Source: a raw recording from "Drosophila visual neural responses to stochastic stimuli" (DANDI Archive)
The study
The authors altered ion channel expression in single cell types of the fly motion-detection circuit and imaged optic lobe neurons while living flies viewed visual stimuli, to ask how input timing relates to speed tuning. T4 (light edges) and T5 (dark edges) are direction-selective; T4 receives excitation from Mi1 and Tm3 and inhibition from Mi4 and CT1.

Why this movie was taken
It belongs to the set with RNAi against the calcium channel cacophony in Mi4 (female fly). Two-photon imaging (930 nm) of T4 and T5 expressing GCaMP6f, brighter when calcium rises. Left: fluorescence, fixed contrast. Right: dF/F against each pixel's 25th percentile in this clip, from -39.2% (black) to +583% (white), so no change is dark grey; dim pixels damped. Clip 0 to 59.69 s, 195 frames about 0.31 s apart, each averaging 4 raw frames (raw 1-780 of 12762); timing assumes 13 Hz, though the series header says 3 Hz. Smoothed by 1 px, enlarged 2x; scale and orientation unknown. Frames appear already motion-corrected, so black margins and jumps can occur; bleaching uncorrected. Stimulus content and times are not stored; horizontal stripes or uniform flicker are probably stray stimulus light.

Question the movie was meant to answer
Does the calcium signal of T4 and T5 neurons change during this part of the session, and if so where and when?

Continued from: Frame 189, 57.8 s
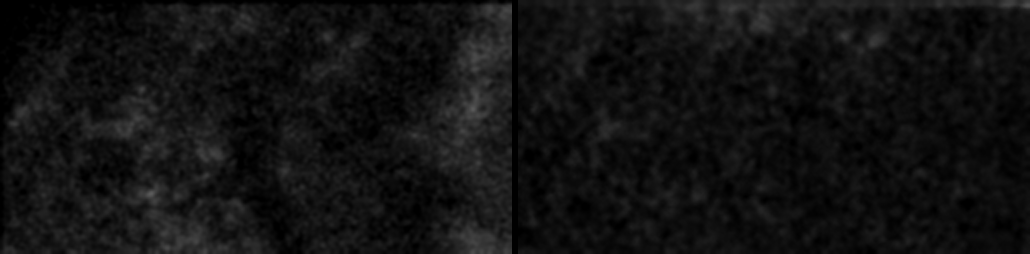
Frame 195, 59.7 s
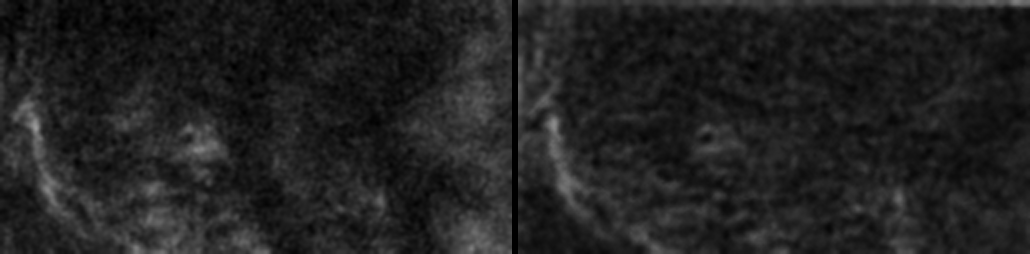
T4 and/or T5 neurites end the clip with a modest calcium rise on both sides of the dark gap that repeats the clip's first one. The curved edge process reappears from 58.2 s and is continuous by 58.5 s. A column of bead-like sites beside the gap then brightens, with haze along the lower border, and by 58.8-59.4 s a patch across the gap joins. By 59.7 s the beads have shrunk to a weak ring around a dim centre and the far patch has faded, while the edge process stays raised.

Beads, edge process and far patch form the same pattern as at 9.5–10.5 s, about 49 s earlier, and the stray screen glow rises with them again. A recurring light stimulus driving the same cells is therefore the likeliest cause, which also makes real calcium entry more likely than movement alone. Movement still adds to it: the edge process outlasts the rest and its strands change shape, and the beads smear sideways as if the tissue moved during scanning. In the earlier event the strong sweep from the upper border followed about 1 s after the beads faded; the clip stops too soon to show whether it follows here. The weak patches at 57.8 s fade without growing into a response.

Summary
T4 and T5 neurons compute motion from neighbouring visual inputs, and their axons carry the result to the lobula plate, where calcium entry drives transmitter release. In this clip their GCaMP6f-labelled neurites showed four strong responses, each a wave of calcium that travelled across the tissue in about 2-3 s, on both sides of the dark gap roughly in step. The first (11.4-13.8 s) and second (23.4-26 s) ran from the upper to the lower border; the third (33.2-35.7 s) and fourth (45.5-48.5 s) ran the opposite way. A weaker, scattered rise preceded the first (8.9-10.8 s), and the same sites rose again at 58.5-59.7 s. An even glow, also present outside the labelled tissue, rose around the first and third waves and the last rise, and fell around the second and fourth. It is probably stray screen light, and it follows a similar timetable in other flies of the dataset. The likeliest reading is light edges, then dark edges, crossing retinotopically ordered cells in two opposite directions. Brain movement changed focus repeatedly and probably exaggerated the fastest handovers.

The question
The movie answers this. Calcium clearly changes: neurites in the neuropil beside the dark gap rise most at 12.3-12.9, 24.6, 33.5-35.4 and 46.8 s, some sites exceeding the dF/F range in the first three, against near-rest frames such as 4-8, 28-32 and 52-57 s. Tissue across the gap responds less strongly in most waves, best at 25.2, 33.5, 34.8 and 47.7 s. The sustained dF/F of about 40% between waves is mostly stray light, so it should not be read as calcium. The edge fibres, the far region's compact profiles and the 41.8 s site are uncertain because focus changes. The movie cannot assign layers or prove which waves are T4 and which T5. It cannot show an effect of Mi4 knockdown: moving responses at similar times occur in another Mi4 knockdown fly and, less completely in view, in the Tm3 driver control. Durations depend on the assumed 13 Hz; at 3 Hz they would be about four times longer.

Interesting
First, waves with a rising glow and waves with a falling glow come in pairs that travel the same way. In other work T4 responds to brightness increments and T5 to decrements [PMC5582866], so the first and third waves may be mainly T4 and the second and fourth mainly T5. Confidence is high for the directions, moderate for light and dark edges, low for the cell assignment. Align the recording to the stimulus file and repeat with T4- and T5-specific drivers.

Second, different sites prefer different waves. The beads beside the gap reach about 500% and 375% dF/F in the third and fourth waves but stay near 80-115% in the first two, while a cluster on the neuropil's edge side is strong in the first three and near 65% in the fourth. They could be layers with different preferred directions. Confidence is moderate for the pattern, since focus shifts, and low for the cause. Map direction tuning in both sites over repeated trials.

Third, two bead sites brighten alone at 18.5 s, while the glow is steady. This could be spontaneous activity, a local stimulus or, speculatively, weakened inhibition from Mi4. Confidence is moderate that the rise is real. Compare event rates in darkness between knockdown and control flies, with a calcium-insensitive red marker to remove movement.

